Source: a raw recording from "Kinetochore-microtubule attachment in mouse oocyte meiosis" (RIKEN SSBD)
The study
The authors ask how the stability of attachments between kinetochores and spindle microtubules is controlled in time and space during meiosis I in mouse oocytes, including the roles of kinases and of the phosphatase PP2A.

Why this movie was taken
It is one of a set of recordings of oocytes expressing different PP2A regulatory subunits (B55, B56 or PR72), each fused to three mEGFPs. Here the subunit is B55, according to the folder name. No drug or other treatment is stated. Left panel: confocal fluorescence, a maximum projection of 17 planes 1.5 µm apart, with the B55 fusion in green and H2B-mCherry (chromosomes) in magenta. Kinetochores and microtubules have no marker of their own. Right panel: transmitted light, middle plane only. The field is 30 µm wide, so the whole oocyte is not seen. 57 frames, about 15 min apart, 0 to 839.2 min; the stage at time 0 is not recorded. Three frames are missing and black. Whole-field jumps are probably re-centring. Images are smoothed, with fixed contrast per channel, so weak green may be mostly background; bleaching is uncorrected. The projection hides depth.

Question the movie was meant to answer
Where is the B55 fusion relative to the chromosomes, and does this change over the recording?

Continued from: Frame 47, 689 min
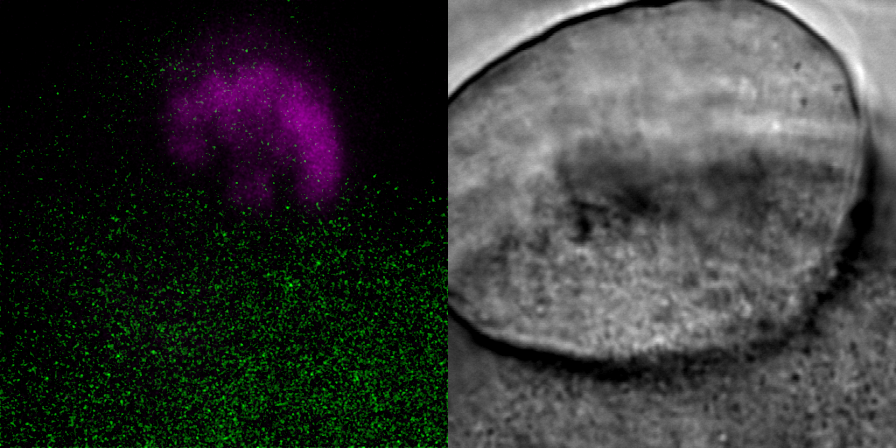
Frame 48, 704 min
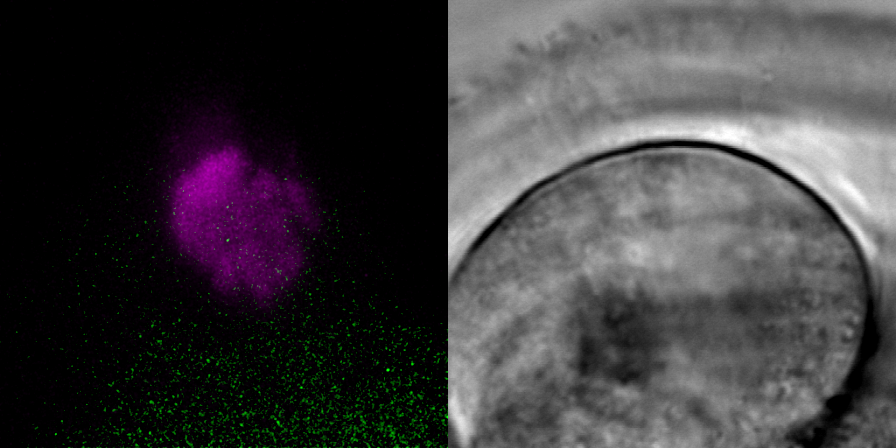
The polar body's chromosomes have gathered into a tighter group, 45 to 60 minutes after homologues began to part. The open H2B-marked arch has become a lumpy, nearly continuous mass about 10 µm across, perhaps because late-anaphase or telophase spindle remnants draw the chromosomes together. A tilt that brings the arch into another view could look similar, and no decondensation can be claimed from this blurred signal. The mass also now sits just beneath the lobe's outer edge in projection.

The lobe remains rounded and about 28 µm wide, with a dark cleft still indenting one side near its base, so the protrusion persists. Most of the base is out of view, leaving neck closure unresolved, and the oocyte's own set is not seen.

B55 stays low over the outer lobe and rises gradually towards its base and the oocyte, again favouring depth over a sharp partition. Scattered grains over the chromatin show no enrichment, so its gathering involves no detectable B55 recruitment.

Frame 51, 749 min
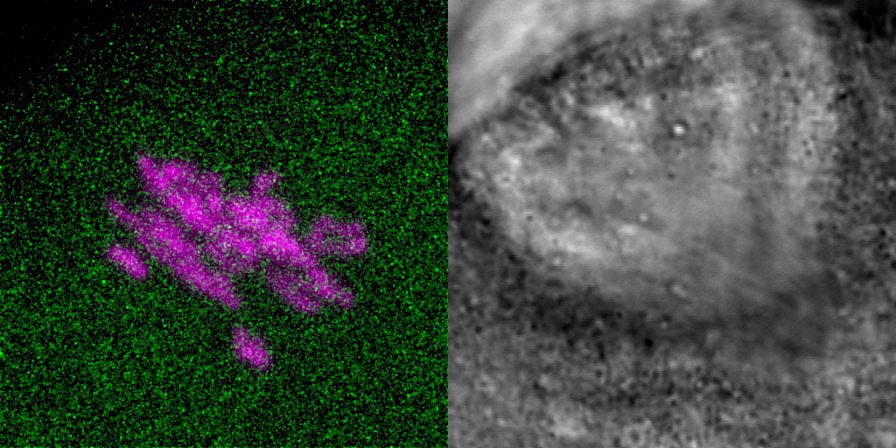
The chromosomes remain condensed 90 to 105 minutes after homologues began to part. This fits oocyte meiosis, which goes from meiosis I to II without an intervening interphase, as Cdk1 activity recovers. The polar body's H2B-marked set spreads to about 17 µm by 719 min and stays elongated at 734, so the tightening I noted at 704 was probably a tilted view, not lasting gathering. A faint, blurred H2B patch about 7 µm beyond it at 734, towards the oocyte, may be the oocyte's own set far out of focus.

By 749 H2B shows sharp, separate rods in B55-rich cytoplasm. This is probably the oocyte's own set, brought into view by re-centring or rolling, though the jump prevents tracking it. Several rods lie parallel, perhaps in a forming meiosis II spindle, while at least two small bodies lie apart. No spindle fibres are resolved, and the smooth zone around them could be spindle or overlying polar body.

B55 covers chromosomes and cytoplasm evenly, with neither enrichment nor the nuclear exclusion seen in prophase, so no sealed nucleus is evident. Its abrupt brightening only restores the level seen just before anaphase and probably reflects the new view rather than accumulation.

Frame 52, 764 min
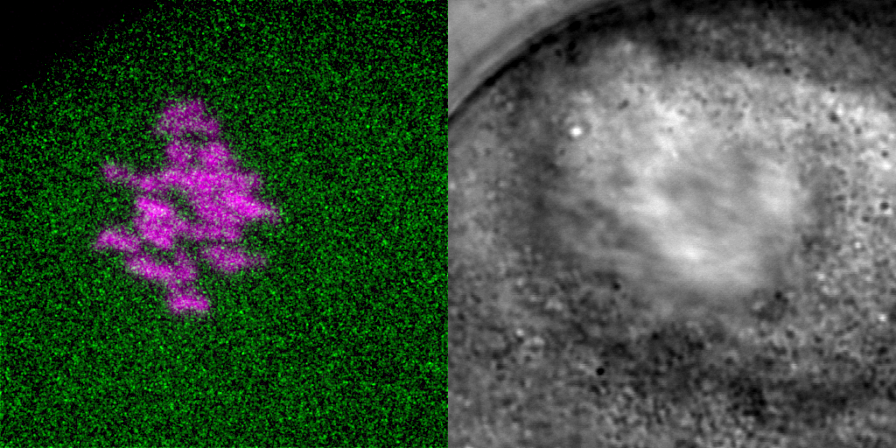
The oocyte's chromosomes are probably being drawn together on a forming meiosis II spindle, 105 to 120 minutes after homologues began to part. The elongated H2B-marked group at 749 min has become a ragged mass about 14 by 12 µm by 764, and the two small bodies then lying apart are no longer isolated. They may have been pulled in, but the view has changed too much to track them, and a different tilt could also compact the group in projection. Short, roughly parallel rods stick out on both sides across its longer axis, suggesting an early, uneven plate rather than a finished metaphase II alignment.

Transmitted light shows a smooth, organelle-poor zone with faint streaks, overlapping the chromosomes and running near the rods' direction. This favours a spindle, though overlying polar body is still possible and no poles are resolved.

B55 stays even over chromosomes and cytoplasm, dimming only towards the oocyte's edge, so this gathering involves no detectable recruitment.

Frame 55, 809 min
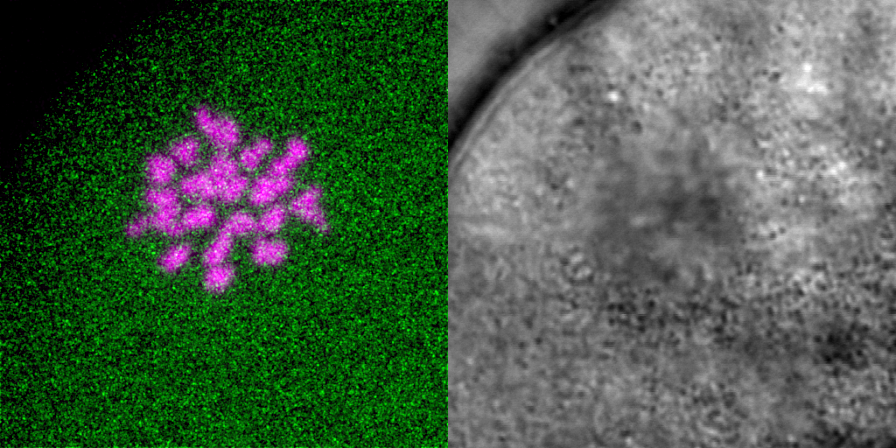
The oocyte is probably at late prometaphase or metaphase II, 150 to 165 minutes after homologues began to part, with its plate turned to face us. At 779 min H2B marks a compact oblique mass with rods protruding from both sides and one body lying about 5 µm away. That body is no longer isolated by 794, though it cannot be tracked. By 809 the mass has opened into a rosette about 13 µm across, with roughly 20 mostly separate bodies. This fits 20 dyads, but overlap prevents an exact count.

Spindle rotation or oocyte rolling towards the optical axis explains such opening better than a lost alignment, although depth is hidden and real spreading remains possible. The transmitted-light streaks fade, leaving a smooth, organelle-poor patch over the chromosomes, as expected for a spindle seen end-on. The bright zone at 764 was therefore not itself a reliable spindle marker.

B55 stays even between and over the now well-resolved chromosomes, without kinetochore-like foci, so any local pool remains below detection. Its signal around them has risen by about 70% since 749 min. The chromosomes probably now lie at a shallower, clearer depth, so much of the earlier dimming may have been optical, though new synthesis could add to the rise.

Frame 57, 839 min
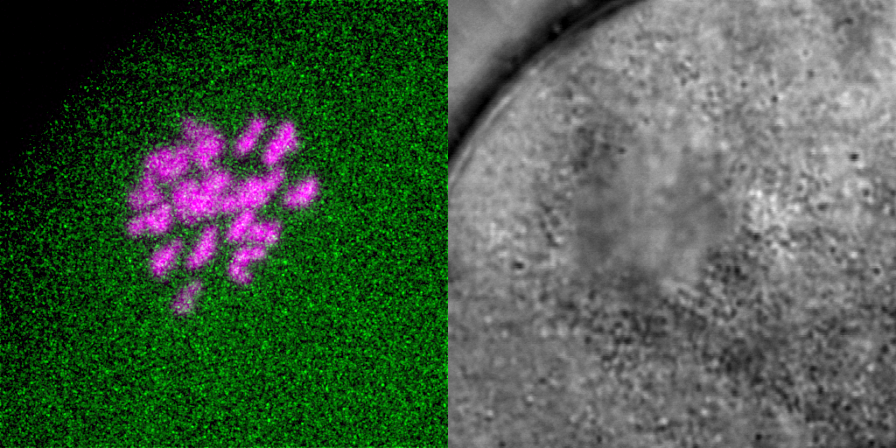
The oocyte ends the recording still in meiosis II, 180 to 195 minutes after homologues began to part, with its chromosomes condensed and no sign of two sister sets separating. Mouse oocytes normally stop at metaphase II until fertilisation, held by Emi2's inhibition of the APC/C, but this group may not have fully aligned. One H2B-marked body stands off at 824 min, and a dimmer one lies about 3 µm away on the same side at 839, possibly a chromosome with unbalanced attachments.

By 839 many bodies have become short, nearly parallel rods in a group still about 13 µm across. Spindle tilt away from the end-on view could reveal a shared pulling axis, though an oblique plate and continuing prometaphase remain indistinguishable.

B55 stays diffuse around the chromosomes. A B56 fusion imaged in the same way lights up the meiosis II chromosomes in clear foci, so a pool of that strength would have been seen here. Across the movie, the clearest change in B55 is the loss of nuclear exclusion at envelope breakdown, followed by brief brightening in the former nuclear space and, at anaphase, between the parting sets, without lasting chromosomal enrichment. Weak signal and hidden depth leave small kinetochore pools, and local PP2A activity, untested.

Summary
The oocyte divides its chromosomes by letting kinetochores gain balanced microtubule pulls, while kinases and phosphatases probably tune attachment stability. It starts in prophase arrest, with B55 largely excluded from the intact nucleus. The envelope breaks down between 120 and 135 min, probably as Cdk1 activity rises, and B55 enters the former nuclear space. H2B-marked bivalents resolve by 180 min, form a temporary band at 255, reopen into a ring at 270, and become stretched along a shared axis by 330. Spindle streaks are visible from 390 min, and the bivalents form a ragged plate by about 450. The spindle lies near the cortex by 554 min and turns by 599. Homologues part between 644 and 659 min, probably through APC/C and separase activity, and a polar body bulges out by 674. From 749 min, chromosomes probably belonging to the oocyte are condensed without an evident interphase nucleus. They remain in meiosis II at 839 min, with full alignment uncertain.

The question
B55 is mainly cytoplasmic and excluded from the nuclear region at 0 to 120 min, with a hint of leakage at 120, then diffuse over chromosomes, spindle and cytoplasm. The clear change is this loss of exclusion at 135 min, when B55 is briefly up to 1.5 times brighter in the former nuclear space, beside the chromatin. It is also moderately brighter between the parting sets at 659 min. Other B55 oocytes of the set show both changes. No lasting chromosomal enrichment appears in prometaphase (255 min), near metaphase (450), anaphase (659) or meiosis II (809 to 839); over the dense plate B55 is even about 15% lower, probably because chromatin excludes it. Its overall signal near the chromosomes falls by more than half from 135 to 644 min and partly recovers in meiosis II, so bleaching alone cannot explain it and depth probably contributes. The low signal over the polar body at 689 min is probably largely a depth effect, but a lower content is possible.

The movie answers this partly. A B56 fusion imaged the same way shows clear chromosomal foci in meiosis II, so a B55 pool of that strength is absent there. In meiosis I the B56 foci are much weaker, so the negative result is less secure. Kinetochores are unmarked, the signal is noisy, projection can hide small pools, autofluorescence may contribute, and location says nothing about local PP2A-B55 activity.

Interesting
1. The metaphase spindle turns roughly 115° between 554 and 599 min while keeping its plate; the visible cortex turns about 60°, so about half is spindle movement within the cell. It may be weakly anchored, with actin flow turning it. I am fairly sure of the turn, less of its cause, since the oocyte may also roll. Imaging tubulin, actin and cortical landmarks in 3D, with acute actin inhibition, would test this.

2. Compact bivalents stand off at 510, 554 and 614 min, but none is isolated at 644, just before anaphase. Late attachment correction could delay anaphase, but one timing match is weak evidence. Tracking kinetochores with Mad2, with and without Mps1 inhibition, would test it. The small trailing body at 659 min could be followed by the same tracking and chromosome counts.

3. The polar body lobe appears large, at least 27 µm across at 689 min. The spindle's nearly cortex-parallel position before anaphase might enlarge it: in other mouse oocytes, such spindles divide the cell almost equally if they fail to push into the cortex (PMC6168559). Tilt or flattening could mislead. Membrane-labelled 3D volumes, compared with spindle angle across many oocytes, would decide.

